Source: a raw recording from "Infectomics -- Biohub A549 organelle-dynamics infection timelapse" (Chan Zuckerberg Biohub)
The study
An archive of live A549 human lung adenocarcinoma cells carrying fluorescent organelle reporters, filmed in 3D over time on Mantis, a combined label-free and light-sheet microscope, with or without virus. For this marker the record lists dengue virus (9 fields, well B4) and uninfected control (9 fields, well C3).

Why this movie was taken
It is one field of the dengue well (MOI 5), part of a collection made to compare organelle dynamics in infected and uninfected cells; it was not chosen for what it shows. Top panel: light-sheet fluorescence, green = H2B (nucleus), magenta = CAAX (plasma membrane). Bottom panel: label-free phase of the same field, one plane. No channel reports which cells are infected. 44 frames, 27.9 min apart, from 4.5 to 24.5 h after infection (taking the archive's 'hours post perturbation' as the first frame); 0.201 µm per pixel. Virus was added before filming began. Fluorescence is a projection that may not span the cells' whole depth, shown at fixed contrast with gamma 0.7; the brightest parts can saturate. Bleaching, drift and focus are not corrected. Fields of one well can overlap, so they are not independent replicates.

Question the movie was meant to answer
Do the nuclei, plasma membrane and overall form of cells in a dengue-exposed well change over this period, and if so how and when, compared with uninfected cells?

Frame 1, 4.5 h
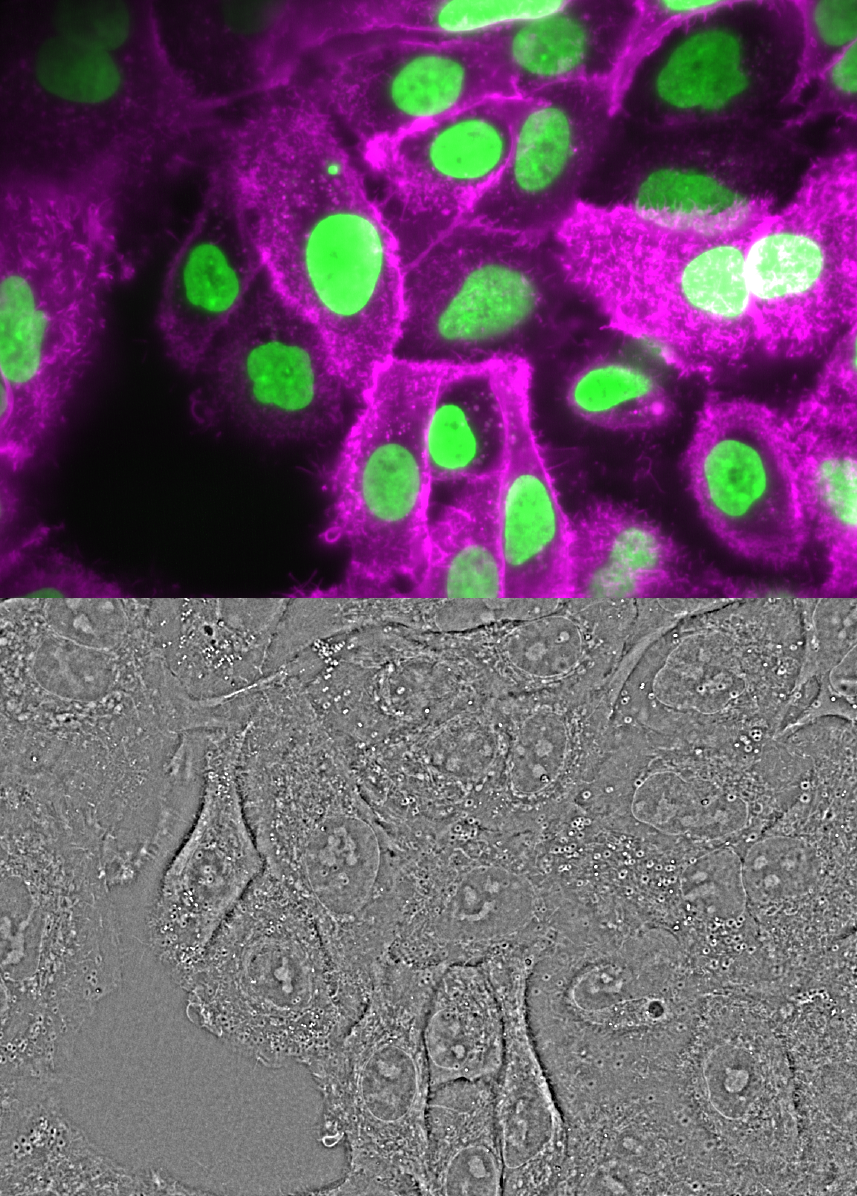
These A549 cells form a lung epithelial-derived sheet in which neighbours adhere, crawl and divide, and in culture they spread into open space. H2B, built into nucleosomes, reports chromatin and would expose mitosis or pyknosis. The CAAX tag is a lipid anchor that holds its reporter mainly on the inner face of the plasma membrane, outlining cell edges and fine protrusions. Dengue is an RNA virus known to enter by endocytosis and replicate on remodelled ER in the cytoplasm, so neither marker reads replication directly. The movie can only show downstream effects on shape, adhesion, division or survival, and attributing them to virus needs the uninfected wells.

At 4.5 h, early in a typical dengue cycle, the cells look viable and well spread. Most nuclei are oval, although the brightest saturate and hide their chromatin texture, and phase shows intact nuclear outlines and prominent nucleoli; no mitotic figure is evident. Membranes carry short, microvillus-like projections, and cells border a cell-free gap. Reporter levels differ widely between cells, probably through unequal expression. Some irregularity already exists: lobed nuclei, a small H2B body beside one large nucleus that is probably a micronucleus, and a compact cell with an indented nucleus beside a dense, round inclusion. Aneuploid cancer cells commonly show such features, so they are a baseline and not evidence of infection.

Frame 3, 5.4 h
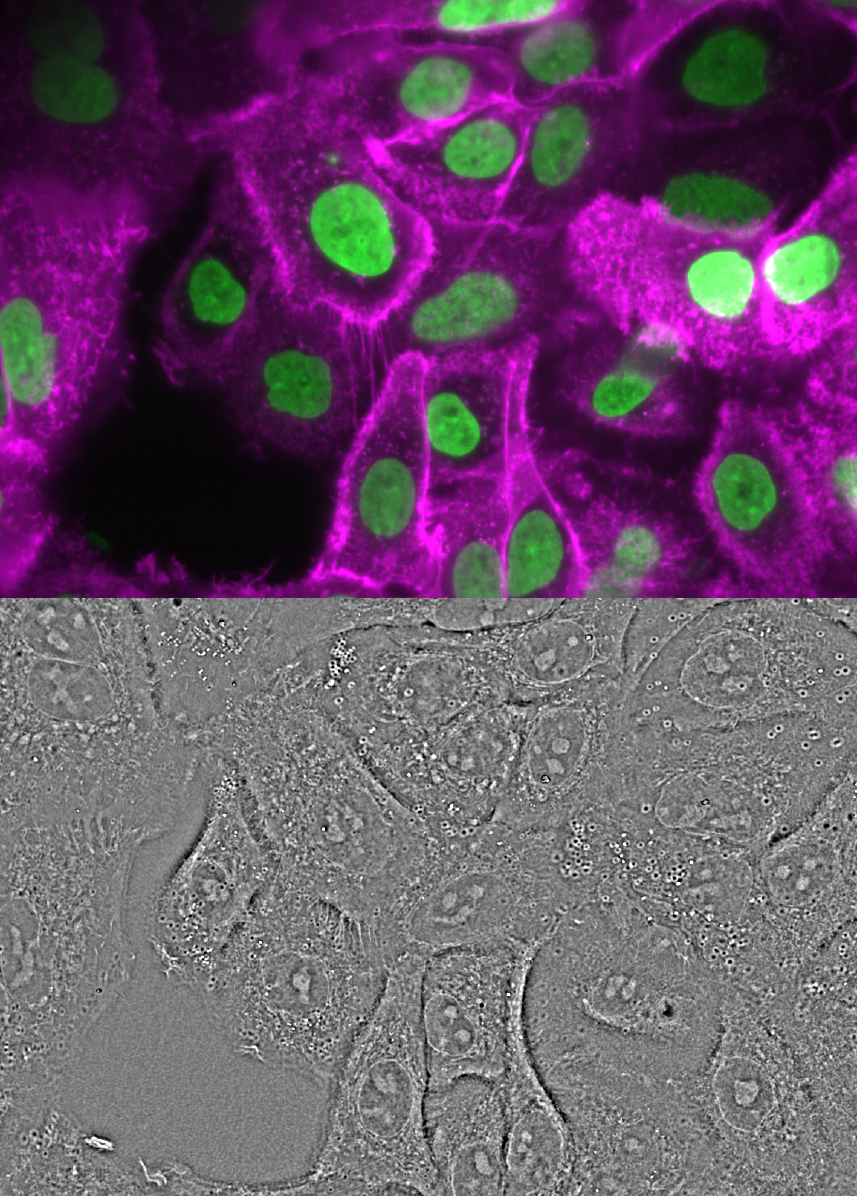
The sheet is still remodelling through ordinary adhesion and migration. The large cell with the presumed micronucleus still reaches the column of narrow cells below it at 5.0 h, but by 5.4 h it has withdrawn that end. It now has a rounded, CAAX-rich margin trailing fine, parallel threads toward its old contacts, also visible in phase. These are probably retraction fibres: actomyosin contraction pulls the rear in faster than some adhesions release, leaving tethers of membrane. Beside the gap, the spindle-shaped cell has shortened, and the two strongly H2B-labelled nuclei have moved apart, with a clear CAAX boundary between their cells.

I see no mitosis, pyknosis or detachment. H2B signal falls across most nuclei while their outlines and nucleoli persist. Uninfected nuclei filmed the same way dim about as fast over the first hours, so this is most likely bleaching and not chromatin loss. With less saturation, chromatin texture becomes visible in more nuclei. Nothing here requires a viral cause, since uninfected A549 cells also migrate and retract.

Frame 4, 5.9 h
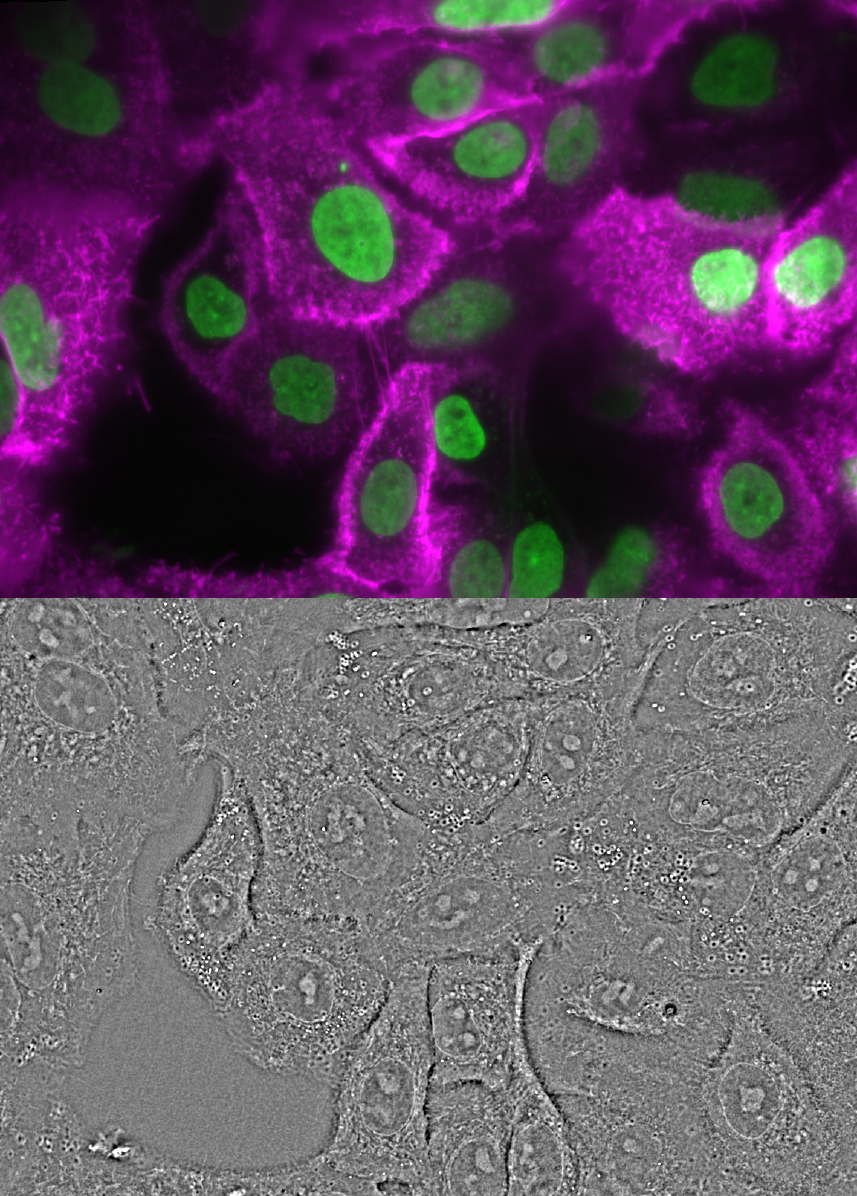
The sheet keeps remodelling gently, and these cells remain intact. The large cell with the presumed micronucleus has mostly resolved its trailing edge: the fine threads are no longer distinct in phase and only a few faint CAAX strands remain, while its margin on the side away from the gap bulges a little further outward. Retraction fibres have probably released or been resorbed as the cell re-spreads. Beside the gap, the spindle-shaped cell has a smoother lower end that abuts its lobed-nucleus neighbour more closely.

CAAX nearly vanishes from most of the narrow column and the broad cell beside it, and H2B almost disappears from the compact cell with the inclusion. Phase still shows their borders, nuclei and nucleoli, and several column nuclei keep their H2B, so this is not membrane breakdown or chromatin loss. Cells outside the patch keep their CAAX, which argues against bleaching or a focus shift of the whole field; a local fault in the light sheet or in the depth sampled is more likely. I see no mitosis, pyknosis or detachment, and nothing that points to dengue.

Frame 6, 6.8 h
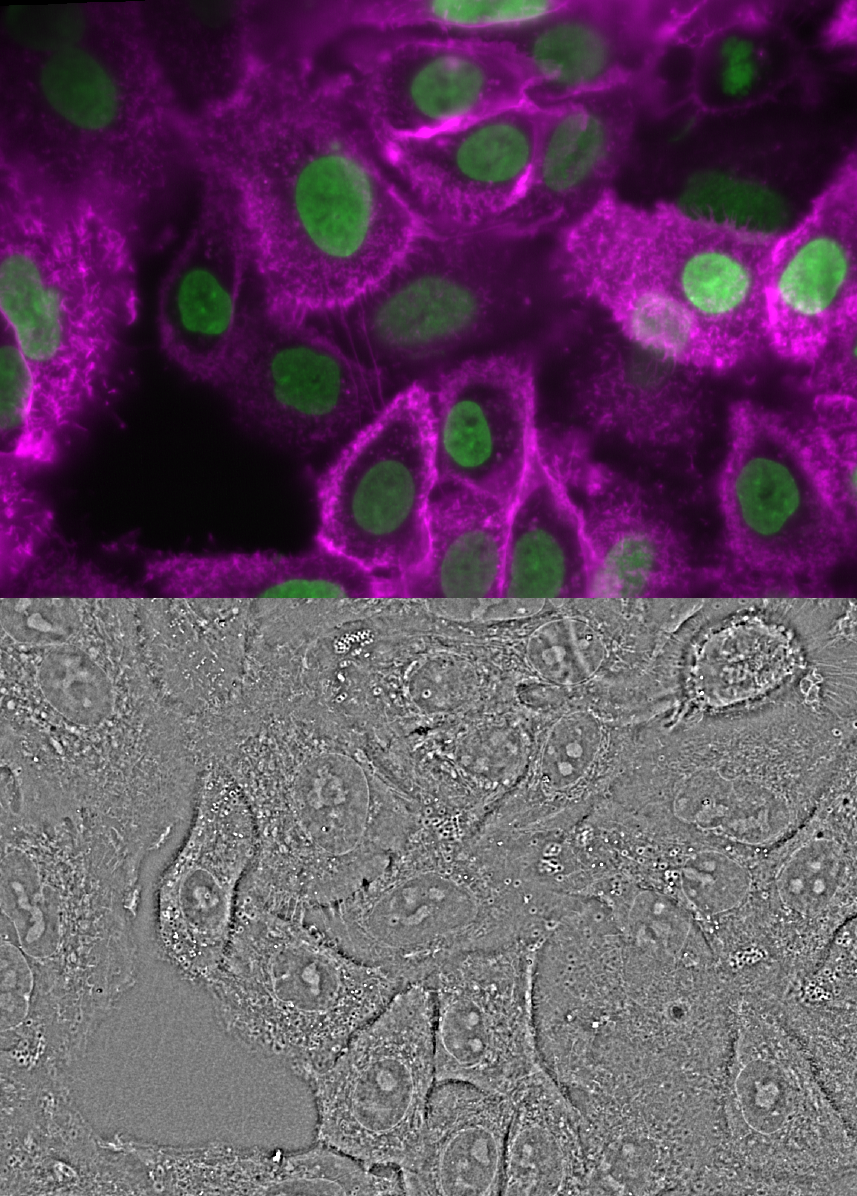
A cell at the upper edge of the sheet has probably entered mitosis. At 6.4 h it was still flat with an oval interphase nucleus; by 6.8 h it has rounded, with retraction fibres around it, and its H2B is concentrated in a small, irregular mass. The former nuclear outline and nucleoli are no longer distinct in phase. This fits chromosome condensation and nuclear-envelope breakdown, with cortical actomyosin tension rounding the cell. Apoptotic shrinkage can look similar, but I see no fragments or obvious blebs; separation into daughters would settle it. Division would show only that this cell still cycles, since its infection status is unknown.

The compact cell has lost its sharp, raised edge, and its nucleus now overlaps the strongly labelled neighbour. The dense inclusion stayed behind, so it may be debris or shed material. CAAX was already back throughout the narrow column by 6.4 h, so the membranes were intact at 5.9 h and the one-frame loss was an imaging fault.

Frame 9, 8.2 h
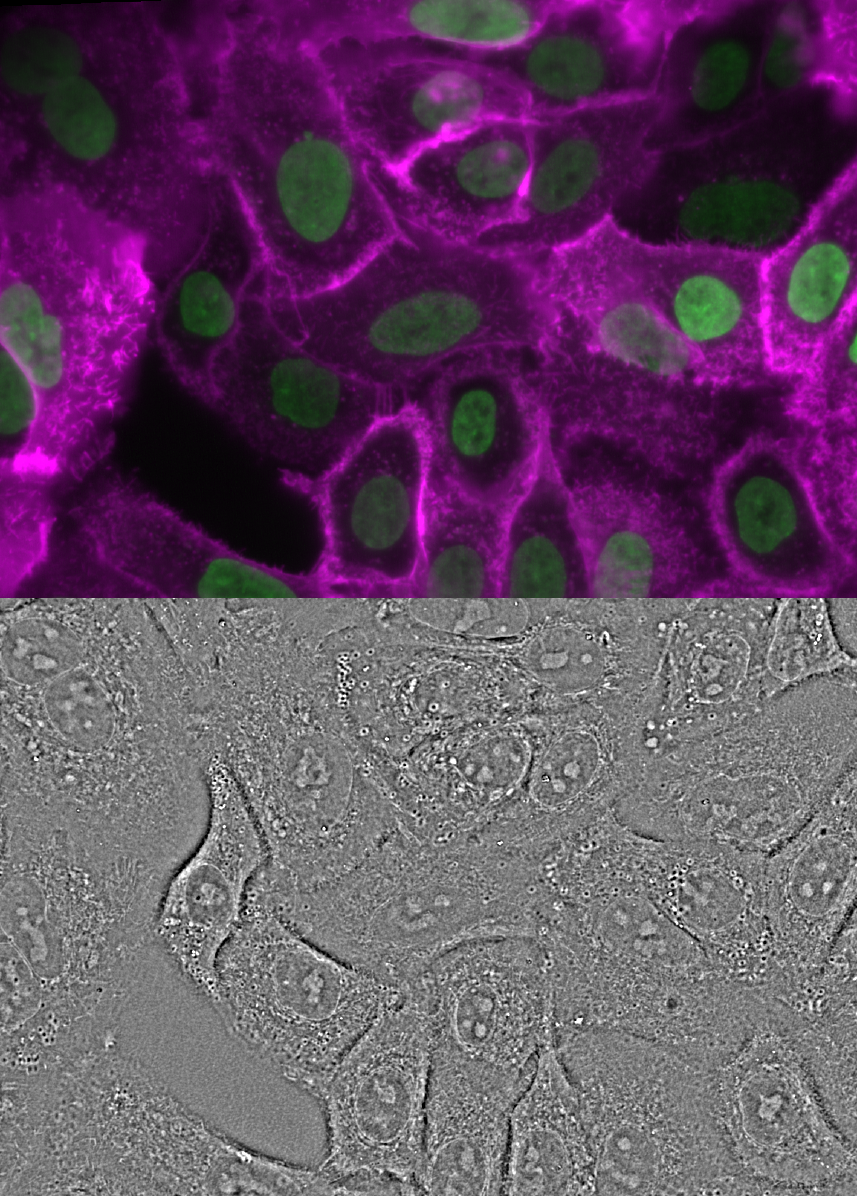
The cell at the upper edge completed division, so its rounding at 6.8 h was mitosis rather than apoptosis. By 7.3 h two rounded daughters each held a compact H2B mass; by 7.8 h they were flattening. Their nuclei are now larger and dimmer, with outlines and nucleoli in phase, as expected when chromatin decondenses after the nuclear envelope reforms. Flat mother to separate daughters took under an hour. At least this cell could divide in the dengue-exposed well; whether it is infected is unknown.

The cell below the gap pushed out a ruffled, CAAX-rich protrusion at 7.3 h, then flattened it into a broad lamella. This is probably actin-driven spreading into free space, and with the cell opposite also advancing, the gap has narrowed. The spindle-shaped cell became more tapered.

The formerly compact cell's nucleus has broadened, probably as it flattens, and CAAX at 7.8 h marks a boundary with its strongly labelled neighbour. Elsewhere, the change from speckled surfaces to outlines probably reflects sampling depth.

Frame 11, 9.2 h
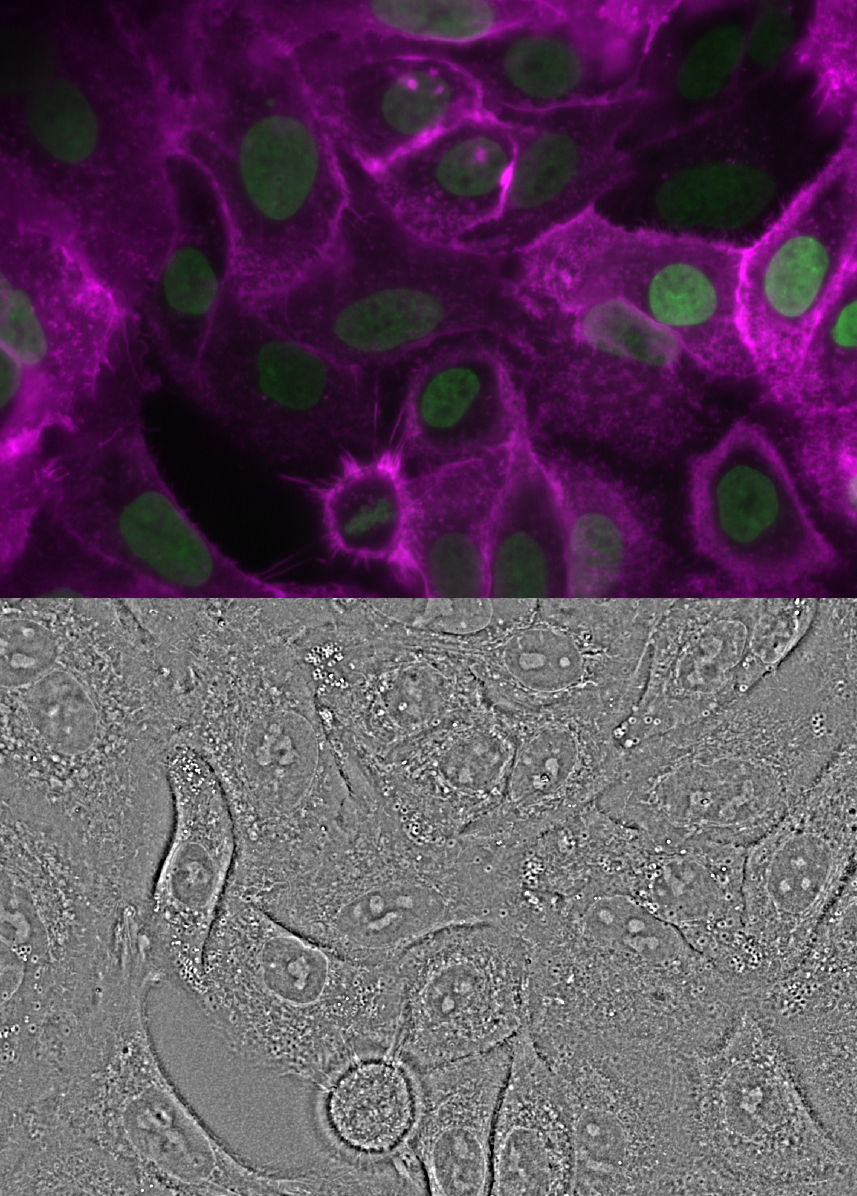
A second cell has entered mitosis, this one at the end of the gap. At 8.7 h it was still spread, with an interphase nucleus; by 9.2 h it is a sphere, its nuclear outline is gone in phase and its H2B forms a narrow oblique bar. That bar fits chromosomes aligned at or near metaphase, presumably held by spindle microtubules the markers do not show. CAAX-rich retraction fibres radiate from its cortex to its old footprint; in other cells such fibres retain adhesion and help orient the spindle. Rounding has also pulled it back from neighbours, locally opening space.

At the gap's other end, the cell below keeps migrating. Its lamella had a ruffled tip at 8.7 h and now reaches up toward the spindle-shaped cell, narrowing that end, while its nucleus follows beyond the general field drift.

Two divisions show that some cells in this dengue-exposed well still cycle; I see no pyknosis or cell loss.

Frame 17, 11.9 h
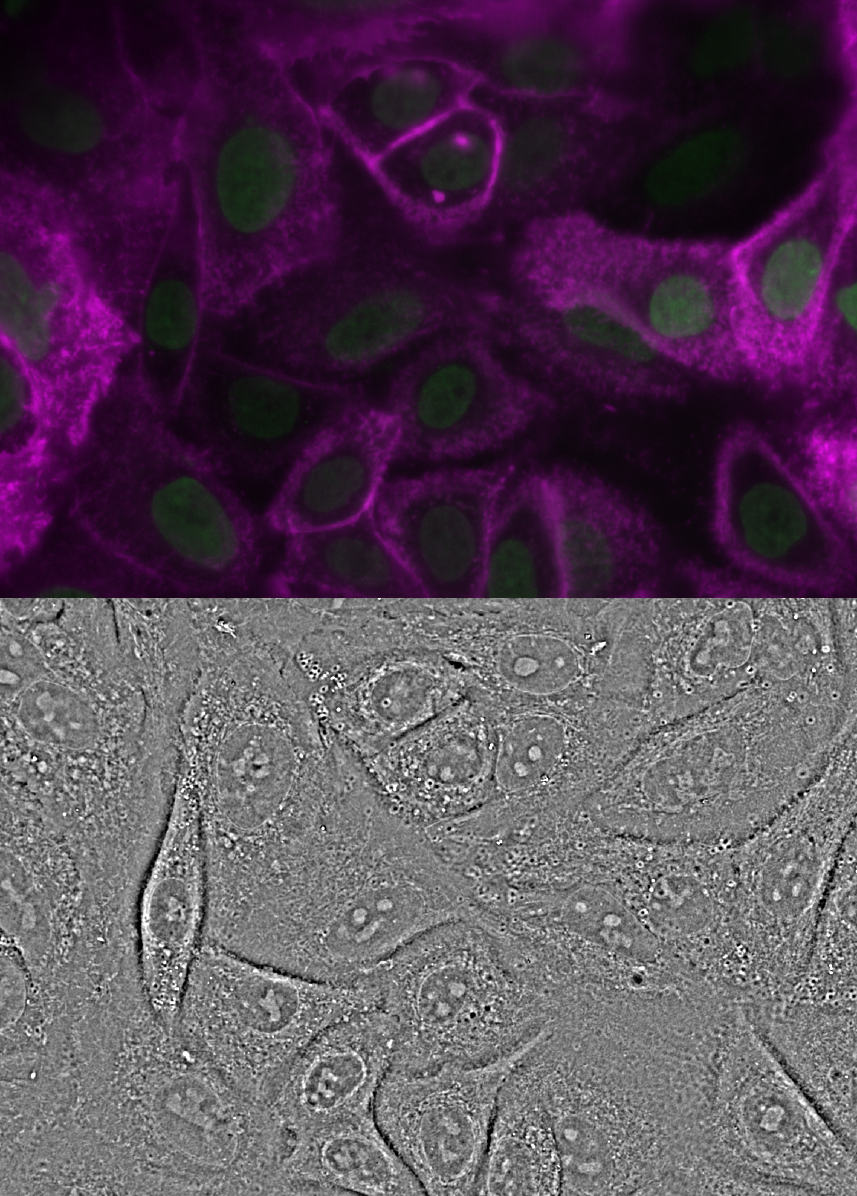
The second division finished and the sheet then sealed its gap. By 9.6 h the metaphase cell had become two daughters with a CAAX-rich boundary between them, confirming the oblique H2B bar as aligned chromosomes. The daughters flattened over the next hour or so and now hold interphase-like nuclei with clear nucleoli, so chromatin has decondensed and the envelopes have re-formed.

The cell below the gap spread toward the daughters as they re-adhered. The gap shrank to a small oval by 10.5 h and was almost gone by 11.0 h. Lamellar crawling probably drove this, though a contractile edge could contribute; neither marker shows actin. The spindle-shaped cell became longer and thinner.

Both of the adjoining CAAX-outlined cells carry a bright CAAX spot over or beside the nucleus, already present before this interval, and the lower one adds spots near its edge by 10.1 h. These may be endosomal or Golgi-region membrane, or surface folds. H2B fades further while nuclei stay intact, and uninfected nuclei fade similarly, favouring bleaching. I see no pyknosis or cell loss by 11.9 h, but that does not exclude infection.

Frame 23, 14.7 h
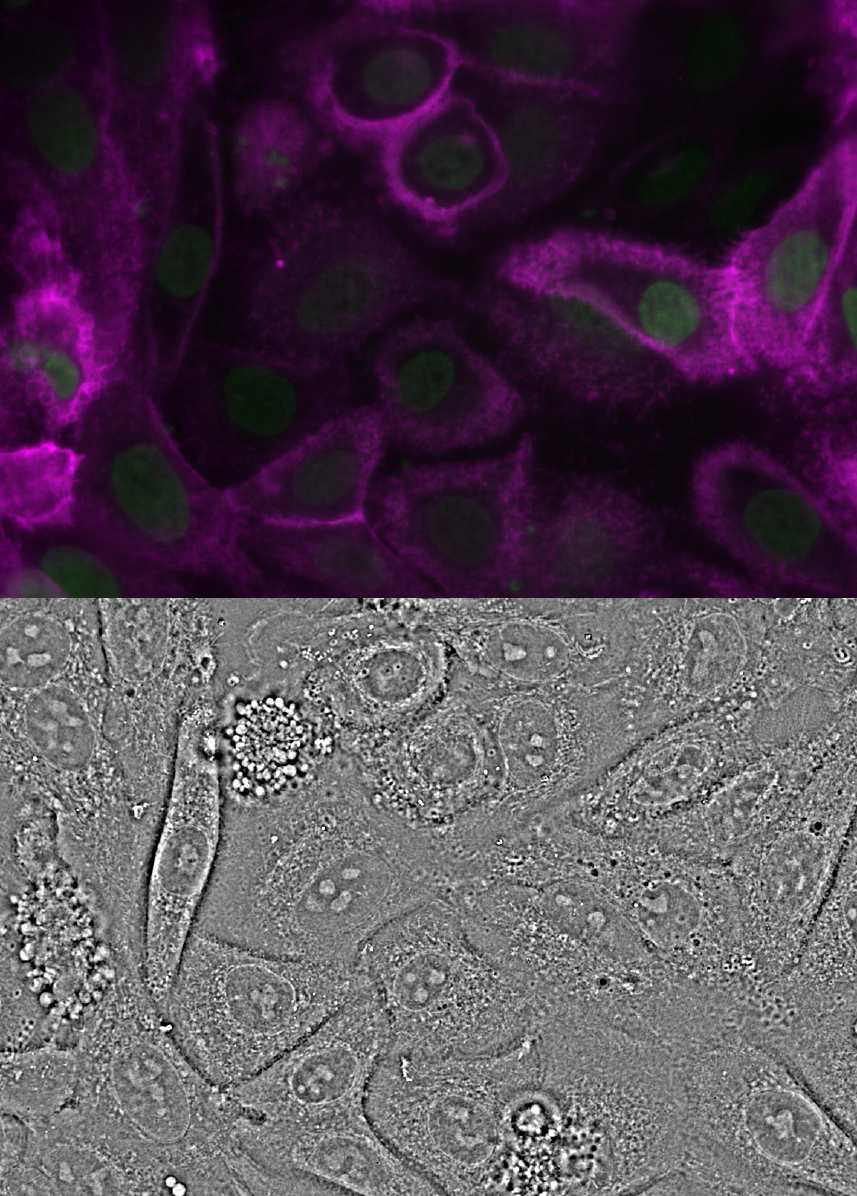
Cell death now begins in this field: three cells collapse one after another, probably by apoptosis. A narrow cell at the base of the column becomes a cluster of blebs by 12.4 h, its H2B briefly a small ring. The large cell that carried the presumed micronucleus, beside the spindle-shaped one, follows by 13.8 h, its nucleus reduced to bright H2B clumps that then fade. The CAAX-rich cell at the sheet's edge keeps an intact nucleus until 14.3 h, then blebs and breaks up its chromatin by 14.7 h, when a fourth blebbing body also shows at the field's border. Each of the three looked spread one frame earlier, so collapse takes under half an hour, as when caspases cleave chromatin and cytoskeletal regulators in other cells. No caspase marker confirms this.

Three uninfected fields filmed the same way dim comparably but show no spread cell collapsing into blebs in this period, so light dose alone explains the deaths poorly. That favours dengue, although which cells are infected is unknown.

Survivors still cycle. Another cell rounds by 12.9 h, bears two H2B masses, and forms two flattening daughters from 13.8 h. Around the corpses the sheet shows no obvious open gap, probably because neighbours spread or already overlapped there.

